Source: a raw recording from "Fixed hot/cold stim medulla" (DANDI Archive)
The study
The authors image live larval zebrafish while the water flowing past them is warmed and cooled, and ask how medulla neurons represent hot and cold. Optical planes were recorded one after another, each during its own run of the same temperature sequence.

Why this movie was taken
It is one plane (index 0) of many, from fish 72 (5 days post fertilisation, nac -/-; Elavl3-H2B:GCaMP6s), not chosen for what it shows. The plane was aimed at the medulla but may include neighbouring regions; no structures are labelled and the picture may be rotated or mirrored. The single grey panel shows nuclear H2B:GCaMP6s: each small spot is a nucleus, brighter when its neuron is active. 171 frames, each a 6.3 s average, cover 0-1068 s, so fast events are blurred. Pixels are 0.893 µm (field about 400 µm). Contrast is fixed; light smoothing; no motion or bleaching correction; slight focal drift is possible. Approximate temperatures: start 24.5 °C; cooling 30-78 s (to 19.2); warming 78-105 s (24.4), 139-166 s (29.9) and 197-227 s (32.7); cooling 308-416 s (19.0); warming 497-544 s (24.5) and 628-665 s (31.5); cooling 733-813 s (25.6) and 868-923 s (19.3); warming 971-1010 s (27.7); cooling 1023-1053 s (25.6); warming to the end (28.5).

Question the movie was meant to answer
Does the fluorescence of individual nuclei in this plane change with water temperature, and if so, where and when?

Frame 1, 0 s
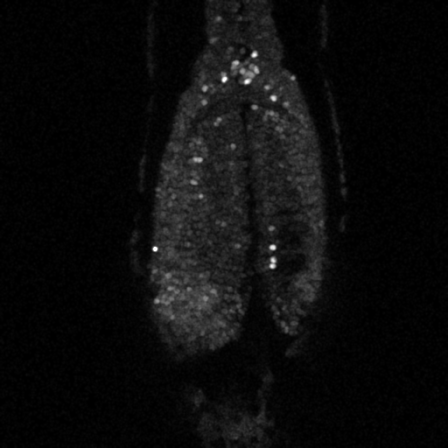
This is the brain of a living 5-day-old larva, probably the medulla. Two halves packed with neuronal nuclei flank a dark midline and taper to a narrow neck that probably continues toward the spinal cord. Dark areas poor in nuclei, including an arched band near the neck and hollows in one half, are probably neuropil or fibre tracts, where a histone-bound sensor gives no signal. The two halves look unequal, which may reflect a tilted plane.

From other work in larval zebrafish, trigeminal sensory neurons detect water temperature and pass it to the hindbrain, where cells can signal warmth, cold or the direction of change, and which helps shape swimming. Calcium entering during firing spreads into the nucleus and brightens H2B:GCaMP6s, which fades over seconds. The heating and cooling sequence will test which cells follow temperature itself and which follow its change.

Now, at about 24.5 °C before the first cooling, most nuclei are dim. A midline cluster at the neck, scattered cells beside it, a short row near the midline farther from the neck and one cell at the lateral edge stand out. They may be firing tonically, or simply carry more sensor or resting calcium; one frame cannot separate these. The broad end is diffusely brighter, with the same ambiguity. This is the baseline, and no temperature response can be read yet.

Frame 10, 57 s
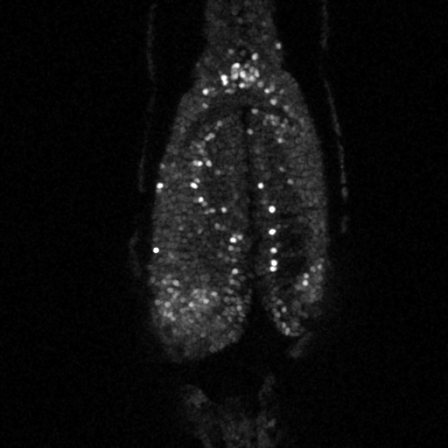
Two waves of activity pass through this plane, and only the second falls within the cooling. The first starts by 6 s, still at 24.5 °C, in a frame where the nuclei blur and the brain shifts by about 2 µm, so the fish moved. By 13 s neurons flanking the midline cluster at the neck, scattered cells in both halves and groups beside the midline are bright together, then mostly fade by 38 s. That shared onset and gradual decline suggest firing around a spontaneous swim or arousal, followed by sensor decay; the shift in position persists, so a change of focus may add to it but does not explain the fading.

A different combination then recruits as the water cools. One midline row rises over 44–50 s, near 22.5 °C, and its counterpart follows 6–10 s later. By 57 s many nuclei at the broad end of both halves join, while the flanking neck cells stay below their earlier peak. This could be a cooling response, but the fish may simply have moved again, and one ramp cannot separate these.

The first row dimmed and recovered, so its brightness reflects activity as well as sensor content. The edge cell noted earlier stays bright almost throughout and remains ambiguous.

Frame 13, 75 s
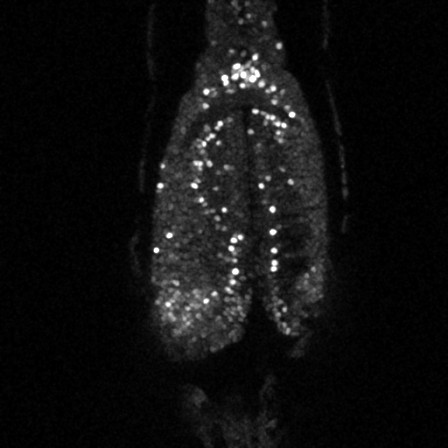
As the water nears its coldest, about 19.5 °C, neurons bordering the arched neuropil band are recruited cumulatively on both sides of the midline. A few nuclei in each arc brighten by 63 s, more by 69 s, and by 75 s both arcs are well lit. The neck cluster and its flanking cells climb in parallel, and the rows beside the midline stay bright or strengthen.

This bilateral build-up over 18 s fits neurons driven by increasing cold or by continued cooling, with slow nuclear calcium accumulation smoothing the rise. It weakens the idea of one brief swim, which should already be fading, but repeated swimming provoked by cold could produce the same build-up. Neighbouring dim nuclei hold their positions, so a focal shift is unlikely.

The broad end behaves differently: its lateral group in one half dims after 57 s, while elsewhere there individual nuclei rise or fall. Those cells may respond transiently, or to something other than temperature. The coming warming should help separate cold-driven from cooling-driven activity.

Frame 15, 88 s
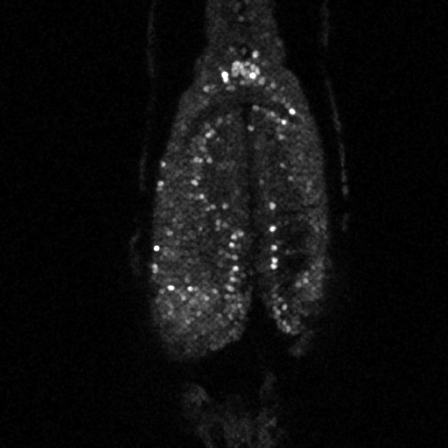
As the water begins to rewarm, the neurons recruited during cooling lose activity together. Both arcs bordering the neuropil band are slightly dimmer by 82 s and much dimmer by 88 s, as are most of the neck cluster and the cells around it. Firing has probably dropped, with sensor decay slowing the visible fall. The early onset, when the water is still near 20 °C, leans toward neurons driven by falling temperature, but adaptation, intense cold or the end of a swimming bout could look similar.

The population is mixed: the midline rows dim only modestly, and single cells by the neck and in one arc stay bright, perhaps from slower decay or sustained firing. At 88 s a few nuclei become bright along the inner border of the broad end, where it meets the rest of that half; these are possible warming responses.

The brain also drifts a little over 2 µm toward the neck, so some gains or losses may reflect focus. Selective dimming beside persistent cells argues against focus explaining it all.

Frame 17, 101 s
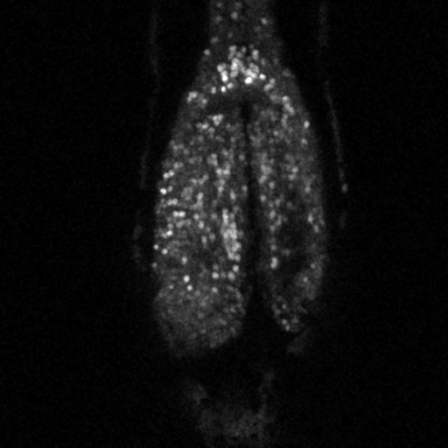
Warming first silences the cooling-recruited neurons further, then a sudden event lights up much of the plane. By 94 s, near 22 °C, the midline rows, which had outlasted the arcs, also dim strongly, so their persistence was mostly a delay. As they fade, a few lateral nuclei in both halves begin to brighten, possibly in response to the relief of cold. The edge cell and the nuclei along the inner border of the broad end stay bright.

By 101 s, a few degrees warmer, many previously dim nuclei brighten in both halves and into the neck, including a dense group beside the midline in one half and many lateral cells. The broad end does not join in, and its border nuclei do not keep climbing, which weakens my suggestion that they respond to warming.

So abrupt and widespread a change probably reflects a struggle or swim, perhaps triggered by warming. Nuclei look smeared and the brain's outline and arched band have shifted, so the fish probably moved. Different cells may now be in focus, and the flash cannot yet be called a warming response.

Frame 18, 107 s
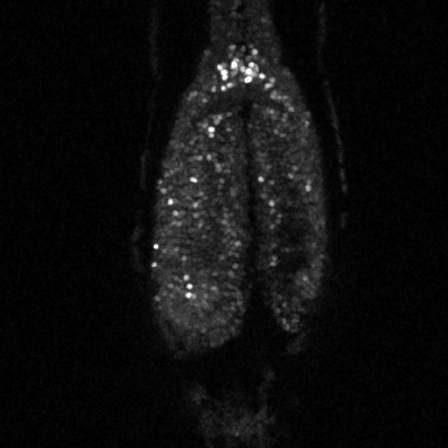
The widespread activity largely subsides within one frame as warming ends near 24.4 °C, leaving a smaller set of active neurons. The dense group beside the midline and many lateral nuclei are far dimmer, but many still hold a faint residue in the same places. That is what a short burst of firing followed by sensor decay would leave, so much of the flash at 101 s was probably real neural activity. The smeared nuclei show that the fish also moved, perhaps in a struggle, and other cells coming into focus may have added to it. A motor or arousal burst, a response to warming, and a focus change cannot be fully separated here.

Neurons in the neck cluster are a clear case of real activity: after dimming early in the warming, several are now very bright and sharply resolved. Isolated cells in both halves also stand out, including a pair near the arched neuropil band and a short chain at the inner border of the broad end, where one more nucleus brightens. These cells may have fired with the movement or during the warming. The cold-recruited arcs stay mostly dim, and the next warming should help separate these possibilities.

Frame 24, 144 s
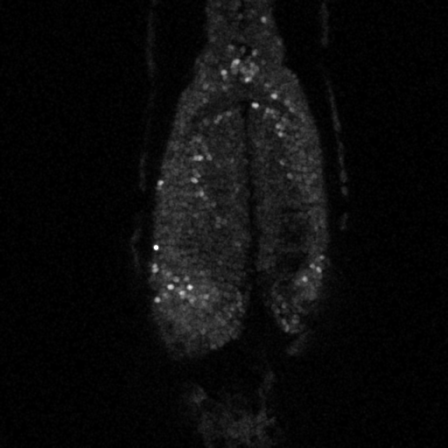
During the pause near 24.4 °C, activity from the preceding event winds down. Many scattered nuclei have dimmed by 113 s, whereas the neck cluster and the chain near the broad end fade over tens of seconds. That slow decline at a steady temperature suggests firing that tapers off plus slow loss of nuclear calcium signal, not a sustained report of warmth.

A few neurons act independently: one beside the midline at the arched band appears by 119 s, peaks around 126–138 s, then dims, and several in the arc on its side brighten from about 132 s. Both precede the warming, so they are probably spontaneous or delayed responses.

At 144 s, just after warming resumes, nuclei bordering the broad end brighten abruptly in both halves, while the neck cluster keeps dimming. A few border cells also brightened early in the first warming, so my warming idea regains support, perhaps as a transient onset response. Similar activity at 57 s during cooling, and a slight brain shift now, argue for caution.

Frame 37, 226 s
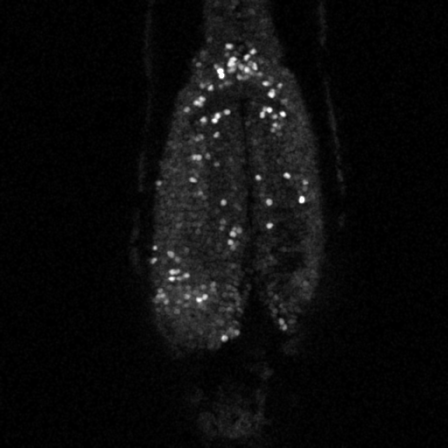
Heating recruits neurons bordering the arched band and in the neck cluster, so I should qualify my earlier reading of the arcs as driven by cold or cooling. Both arcs, faint at 144 s, light up on both sides by 157–170 s as the water nears 30 °C. They remain partly lit at 188 s on the plateau, when blur may exaggerate their dimming, and are bright again from 201 to 226 s as it approaches 32.7 °C. Several of these nuclei were also active near the coldest water, so they may report departure from a comfortable temperature, or drive or follow swimming provoked by either extreme.

The midline rows behave differently. Both flash together at 157–163 s, at 195 s and from 207 to 226 s, and fall back to baseline between. Smeared nuclei at 157 and 214 s show that the fish moved around some of these flashes, so the rows probably have a motor or arousal drive as well as their cold drive.

Nuclei at the inner border and lateral part of the broad end peak at 151 s, are sparse by 195–201 s while the water is no longer warming, and climb again from 214 to 226 s. Activity on both ramps supports a response to warming, though movement could contribute.

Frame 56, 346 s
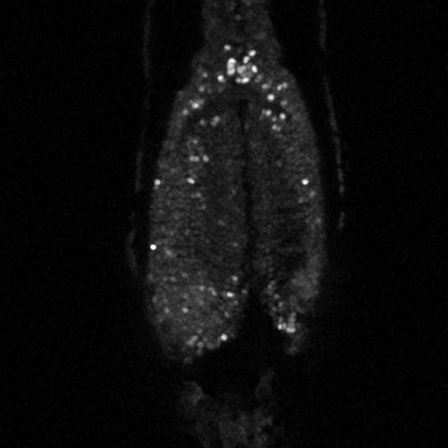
Neurons along both arcs and in the neck cluster stay active through most of the hot plateau, which favours a signal for heat itself over one for warming. They are bright at 226 s, partly dimmer at 245 s, and well lit again from 264 to 308 s while the water holds near 32 °C, far longer than sensor decay after one swim would allow. Repeated heat-driven swimming could still sustain them, because both midline rows keep flashing together, at 245–251, 264, 289 and 320–327 s, and nuclei smear in two of these frames.

The arcs remain lit at 327 s, but by 346 s, near 27 °C, the inner arc in one half fades strongly and other arc cells fade modestly, while the neck cluster stays bright. The arcs may therefore lose heat drive first. A lateral cell lit since about 214 s fades with them while its neighbour stays bright, so it too is probably heat-active rather than lost from focus. The row flashes have also stopped.

The lateral group at the broad end, active at 226 s, is quiet by 245 s, so it may respond transiently to warming or movement. At 346 s a different set, along the free rim of the broad end in both halves, begins to brighten as the water cools.

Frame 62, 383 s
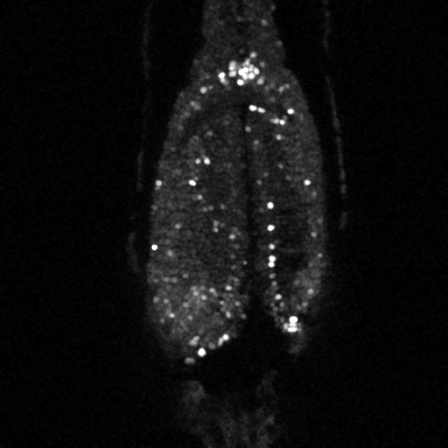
Cooling shuts down one set of neurons and recruits another while the water is still only passing through about 28 to 23 °C. Cells along the free rim of the broad end lead: a compact group in one half and a nucleus in the other brighten by 352–358 s and stay bright. The midline row in one half is barely visible until 364 s, then lights up over 371–377 s, near 24 °C, with a fainter counterpart across the midline by 383 s. The row also rose during the first cooling, nearer 22.5 °C, so a response to falling temperature is now more likely than a fixed cold threshold, since it responds here in warmer water. The rim cells did not light up in that first cooling, which was shorter and started from milder water; a slightly different focal plane could also have hidden them.

Along the arched band, many heat-active cells fade on both sides, while a short chain starting at the midline in one half strengthens. My earlier notes treated the arcs as one population, but they probably mix heat- and cooling-active cells. The neck cluster brightens further, so it is not simply a heat signal.

A slight drift and changed neck outline mean focus could contribute, especially to the one-sided gains.

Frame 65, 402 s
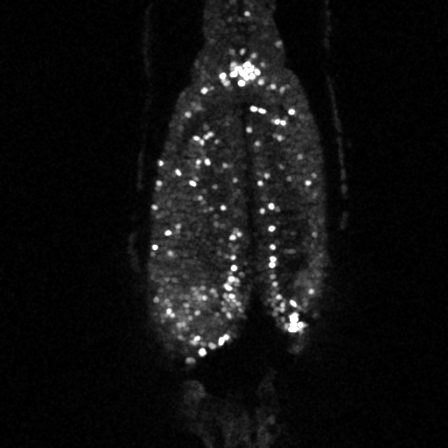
Cooling now recruits the midline row in the lagging half, so this response is bilateral. Four neurons in that row brighten abruptly by 390 s, near 22 °C, and by 396–402 s activity extends along the row in both directions, while the opposite row simply stays bright. My earlier worry that focus explained the one-sided gain is therefore weaker, although a small focal shift could still sharpen so abrupt an onset.

The two rows started about 15 s and 2 °C apart during one steady ramp, so the rate of cooling alone does not explain their timing. Their neurons may have different cold thresholds, or accumulate cooling drive at different speeds.

Other neurons join progressively: a small group behind the arched band from 390 s, then scattered lateral cells from 396 s. The border group at the broad end enlarges, and the neck cluster brightens further. This staggered build-up resembles the first cooling and fits increasing cold drive, though cold-provoked swimming could contribute.

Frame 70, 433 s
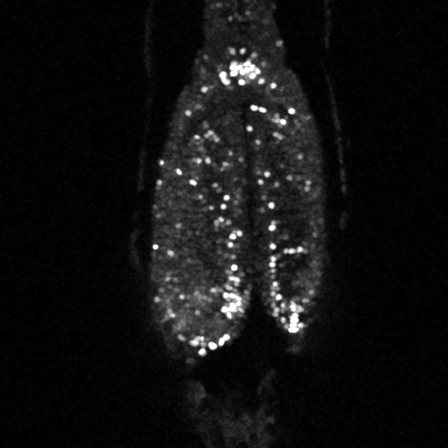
Neurons keep being recruited as the water reaches 19 °C and, from about 416 s, stops cooling. In one half a chain running outward from the midline row lights up in sequence, with two nuclei brightening by 408–415 s and their lateral neighbours by 421–433 s. Across the midline, the cluster where the row meets the broad end strengthens steadily, and cells farther along toward the neck join by 427 s.

Both midline rows and the neck cluster stay bright about 17 s into the cold plateau. Sensor decay alone could hold up old signal that long only partly, and would not explain new gains, so cold itself or slowly accumulating drive now looks likelier than the falling temperature I favoured earlier. Cold-provoked swimming remains possible.

Some lateral cells and one arc dim meanwhile, perhaps adapting. A changed appearance of the border cells suggests slight focal drift, which may contribute to the one-sided chain, though the adjacent row is stable.

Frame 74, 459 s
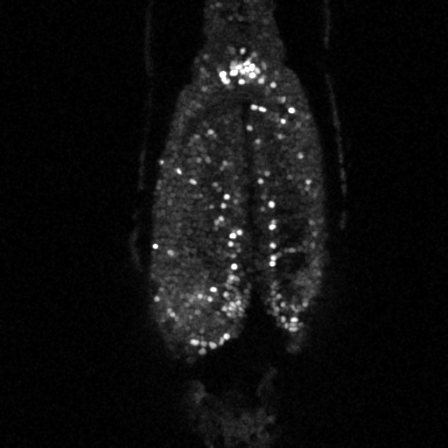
Steady cold now separates transient from sustained neurons. With the water held near 19 °C, the cluster where the midline row meets the broad end, its counterpart across the midline and the outward-running chain all fade gradually from about 440 s. By 459 s the chain is faint and individual nuclei emerge from the previously saturated clusters. The border cells dim more modestly.

In contrast, the discrete midline-row neurons on both sides stay bright 43 s after cooling stopped, as does most of the neck cluster. Ongoing firing probably maintains them, whereas the fading groups have probably adapted or lost a drive linked to falling temperature, with slow sensor decay stretching the decline. My earlier inference that late gains favoured a cold signal therefore fits the rows better than the chain and clusters. Stable neighbours make focus an unlikely cause.

A few broad-end neurons lateral to the fading cluster brighten in turn from 440 to 459 s, perhaps spontaneously or as late recruits.

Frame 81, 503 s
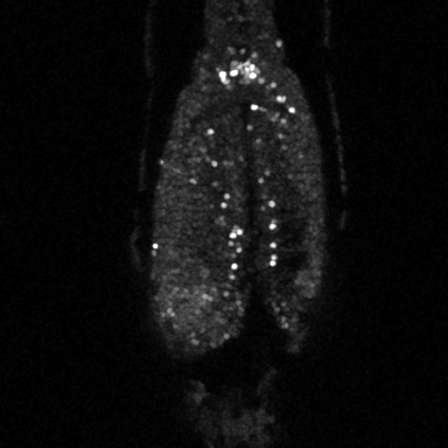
Holding the water near 19 °C for over a minute sorts the cold-active neurons by persistence. Most midline-row neurons on both sides still glow strongly at 496 s, 80 s after cooling stopped. Sensor decay cannot explain that, so they probably fire tonically in the cold, though one row cell gradually weakens and a neighbour appears from about 477 s. In contrast, the medial broad-end clusters, outward chain and border cells decline over tens of seconds, consistent with adaptation or with drive that needed falling temperature. A growing diffuse patch in one half suggests slight focal drift, which may add to these losses.

The neck cluster is mixed, so my description of it as largely sustained needs correcting: several cells dim from about 490 s, before rewarming begins, while others stay bright.

A broad-end neuron flares only around 471 s, probably spontaneously. By 503 s, warming has barely begun and the rows show no clear decline. A cell beside the neck brightens then, but one frame cannot tie it to warming.

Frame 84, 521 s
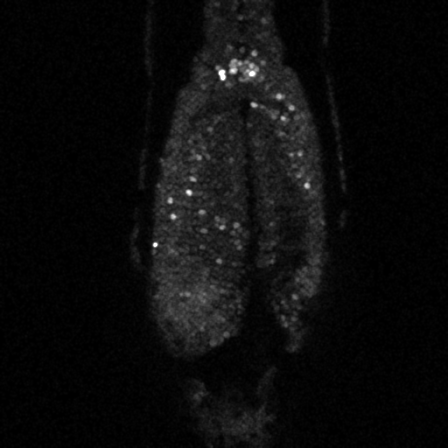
Early rewarming shuts down the neurons that had fired tonically through the cold. Both midline rows dim slightly by 509 s, strongly by 515 s, and have almost gone by 521 s, with the water still only about 22 °C. They also faded near this temperature in the first warming, so they probably need cold that is not being relieved; loss of cold drive or inhibition by warming would look alike here.

As the rows fade, another set of neurons brightens: lateral cells in both halves from 515 s, and a group just lateral to one row. These could be warming responses. However, that group was already a blurred patch that now sharpens, and the dark hollow opposite softens, so a focus shift probably contributes to both gains and losses. The steady edge cell does not rule this out.

Part of the neck cluster and the chain along the arched band dim more slowly. In the first warming the arcs and neck faded before the rows, so the order of shutdown is not fixed.

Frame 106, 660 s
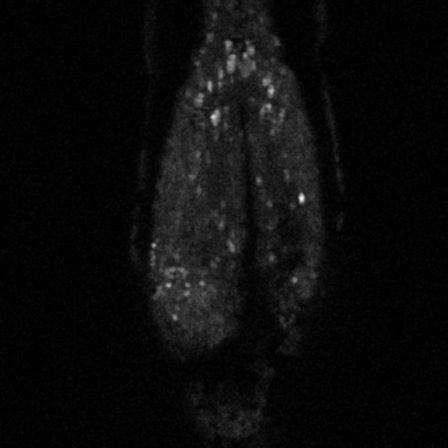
With the water back near 24.5 °C, this plane falls largely quiet. The lateral cells lit during rewarming first climb further, peaking near 528 s at about 22.5 °C, then fade by 547 s although the water has only just stopped warming. They probably signal the relief of cold rather than warmth itself. The neck cluster dims with them. One neuron beside the midline at the arched band stays bright through about 600 s; a cell in this position was also active after the first rewarming, so I may have been too quick to suggest spontaneous activity.

At 609 s, before warming resumes, neck cells, scattered cells in both halves and both midline rows brighten together, then mostly fade by 628 s. This resembles the first event of the recording and probably reflects spontaneous arousal or swimming. These are the same rows that fire in the cold, so cold is not their only drive, and they flash again at 647 s during the new warming.

Heating then repeats its earlier effect. Nuclei at the inner border of the broad end lead in one half by 635 s, near 26 °C, reviving the warming-onset idea. By 660 s, near 30.5 °C, neurons flanking the arched band are bright on both sides. Smeared nuclei again indicate movement, so heat and motor drive remain entangled, and focus may contribute.

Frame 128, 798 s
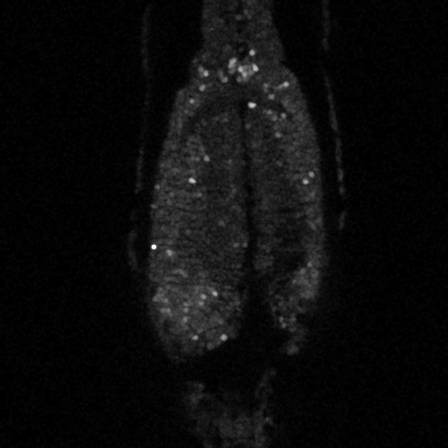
Heat keeps the neurons around the arched band active until cooling releases them, repeating the first hot cycle. After the smeared nuclei sharpen, both arcs stay bright from 666 to 754 s, through the plateau near 31.5 °C and into early cooling, and most are the same nuclei as in the first hot phase. They weaken by 773 s, near 28.5 °C, and are sparse by 798 s, near 27 °C, while the neck cluster persists. This favours sustained heat drive, or swimming driven by it. A bright lateral cell fades by 754 s, as it did in the previous cooling, so it probably belongs to the heat-active set.

Both midline rows flash together at 679–685, 697–716 and 741–748 s and are silent between, with nuclei smeared at 741 s. Short bilateral bursts in hot water, some with visible movement, point to a motor or arousal drive rather than to temperature. At 779 s, in the cooling, one row brightens alone.

Nuclei at the inner border of the broad end stay lit until 729 s, so they are not purely warming-onset cells.

As the arcs fade, a neuron beside the midline at the band brightens. Similarly placed activity followed rewarming, so it may favour intermediate temperatures. Other broad-end nuclei brighten by 798 s, as in earlier cooling, though slight focal drift may contribute.

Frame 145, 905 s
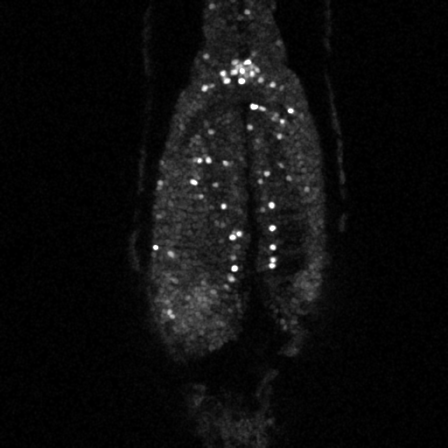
Cooling recruits the midline rows for a third time, in the same order. The first row bursts as the water cools through 26 °C, brightening at 804 s and peaking at 811 s just before cooling stops, then flickers until about 854 s. Its counterpart barely stirs, apart from a brief joint rise at 836–842 s. When cooling resumes the first row returns from 873 s, near 24 °C, and is strong by 886 s; the opposite row follows over 892–898 s, near 22 °C, and is bright by 905 s. The bursts in warm water suggest the first row responds to falling temperature as well as holding tonic activity in the cold, though spontaneous bursts could look similar. The repeated lag of about 15 s supports different thresholds or accumulation speeds; the similar ramp rates cannot separate these.

The remaining heat-active arc cells and the broad-end nuclei lit at 798 s fade early in the hold. The neck cluster stays weak, then builds once cooling resumes. By 905 s scattered neurons in both halves join; cold drive or cold-provoked swimming could explain this, and the crisp nuclei argue against blur.

The midline neuron at the arched band stays bright throughout and its chain strengthens in the cold, so my idea that it favours intermediate temperatures looks wrong; heat may instead suppress it.

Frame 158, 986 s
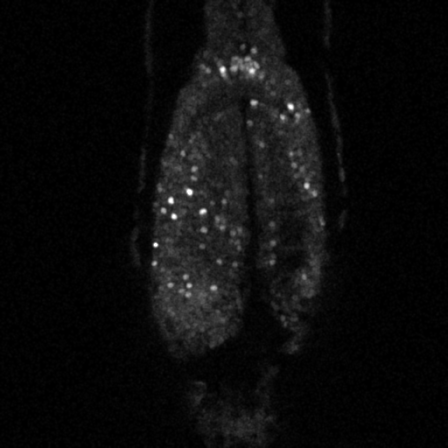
Steady cold again holds the midline rows active. Both are still bright at 974 s, about 50 s after cooling stopped near 19.3 °C, which repeats their tonic cold firing. Many scattered neurons in both halves, the paired cells behind the arched band among them, instead peak near 917–930 s and fade during the hold, probably through adaptation or loss of falling-temperature drive. The rim, medial clusters and outward chain that joined the previous, longer cooling stay dark this time.

At 942 s a dense lateral group beside the arc fires in one half only and is nearly gone by 961 s. The temperature is constant and neighbouring nuclei stay sharp, so this is probably a spontaneous or motor burst, perhaps a turn, not a cold response.

By 986 s, about 15 s into warming and near 21 °C, both rows and the neck cluster have dimmed strongly, while lateral neurons in both halves brighten, many of them the cells that lit in the earlier rewarming. The same exchange occurred near 21–22 °C then, strengthening the case for relief-of-cold shutdown and for lateral cells driven by that relief. However, streaked neck nuclei and a shift of about 2 µm show the fish moved, so focus or motor activity may contribute.

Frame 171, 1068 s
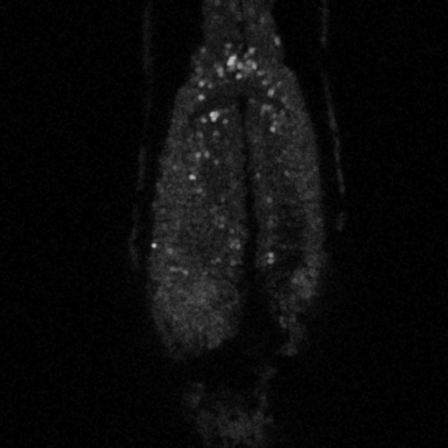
Warming first drives the lateral relief-of-cold cells to their peak, then again recruits neurons around the arched band and in the neck cluster. Several lateral cells in one half are brightest at 993 s, near 23 °C, halve by 999 s and are gone by 1005 s while warming continues, so they respond transiently to leaving the cold. The brain slides almost 5 µm toward the neck from 974 to 1011 s, but it is most displaced after these cells have gone dark, which argues against focus alone.

The arcs and neck cluster are weak at 999 s, near 25 °C, and brighten from 1005 to 1011 s as the water reaches 27.7 °C. They dim by 1030 s, only slightly cooler, stay sparse through cooling to 25.6 °C, and light up on both sides at 1068 s, near 28.5 °C. Brief activity at such modest heat suggests that rising temperature contributes alongside heat itself. Blur at 1005 s and streaked nuclei in the last frame keep motor drive and focus as alternatives.

The midline neuron at the band fades from 986 s and is dim at 1011 s, recovers only partly by 1055 s and is nearly gone at 1068 s, supporting suppression by heat. Midline-row cells partly return at 1068 s, so their drive is not exclusively cold. The edge cell dims at 999–1011 s, as in earlier hot phases, making it a poor focus reference.

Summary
Medulla neurons in this plane, probably informed by trigeminal thermosensors, form groups with different thermal histories. Cooling recruits two rows beside the midline, always in the same order: the first at about 45–49, 371 and 875 s, its counterpart at about 49–58, 388 and 895 s. Both stay bright through steady cold near 19 °C, to 496 s and again to 974 s, then shut down near 20–22 °C on rewarming (94, 515–521, 980–986 s). As they stop, lateral cells in both halves light up briefly (88–101, 515–540, 980–999 s), apparently reporting relief from cold, since they stay dark when the water warms from 24.5 °C upward. Clusters where the rows meet the broad end, an outward chain and cells on the free rim join strongly only in the long second cooling and fade from about 440 s, probably through adaptation or loss of falling-temperature drive. Heating instead lights neurons flanking the arched band on both sides, through the plateaus at 226–327 s and 666–754 s and briefly at 1005–1011 and 1068 s. The neck cluster is active at both extremes. In warm water both rows flash together (157, 195, 214–226, 245, 264, 289, 320, 609, 647, 704, 741 s), often with smeared nuclei, so arousal or swimming adds to thermal drive.

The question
Yes for cold, less specifically for heat. About 87 of 283 bright nuclei follow cold, against fewer than one on average when the temperature trace is shifted in time. The midline rows give the clearest answer: bright at 402 s and through both later cold holds, almost gone at 521 s, and active in all three coolings. Arched-band cells repeatedly brighten in heat: 11 of the 13 lit in the first hot plateau return in the second. Eight of them were also active near 19.5 °C at 75 s, but only two and four in the later coolings. Neck cells change too, but at both extremes. What each group encodes (temperature, its change, or movement) remains unresolved. Tail movement was not shown, and the brain drifts by up to about 5 µm in step with warming and cooling, so focus may bias some responses. The widespread flash at 101 s left a residue in the same cells at 107 s, so it was probably a real burst accompanied by movement. A deeper plane of this fish and one plane of another fish also hold many cold-following nuclei (57 of 353 and 87 of 438), but three planes cannot show generality.

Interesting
1. The two midline rows start in the same order in all three coolings, about 15 s apart in the later two. The second row rises near 22 °C each time, which suggests a threshold; the first starts anywhere from 22.5 to 24 °C and even bursts near 26 °C (804–817 s), more like a response to cooling. I am confident of the order, less of the cause, because a tilted plane could sample different subtypes. Several cooling rates, imaged in volume, would separate these.

2. The relief-of-cold cells fire only as the water warms out of the cold: 14 of 19 found in the third rewarming also rose in the second. Confidence is moderate, because the brain drifts each time; yet the cells go dark while it is still displaced. Warming from several cold levels at different rates, with motion-corrected volumes, would test whether they code relief, rate, or the release of inhibition by the rows.

3. A neuron beside the midline at the arched band is bright in the cold (402 s) and mild water (547, 854 s), but dims in each warming into heat (157, 647, 1011 s). It may be inhibited by heat, making it an opponent to arc cells. Confidence is moderate, because one cell can leave focus. Tracking it in volume, then blocking inhibition, would test this.

4. Neck-cluster neurons rise at both thermal extremes and during events at steady temperature. They may signal aversion or arousal, or drive swimming. Recording tail or motor-nerve activity, including in paralysed fish, and ablating the cluster would distinguish these.

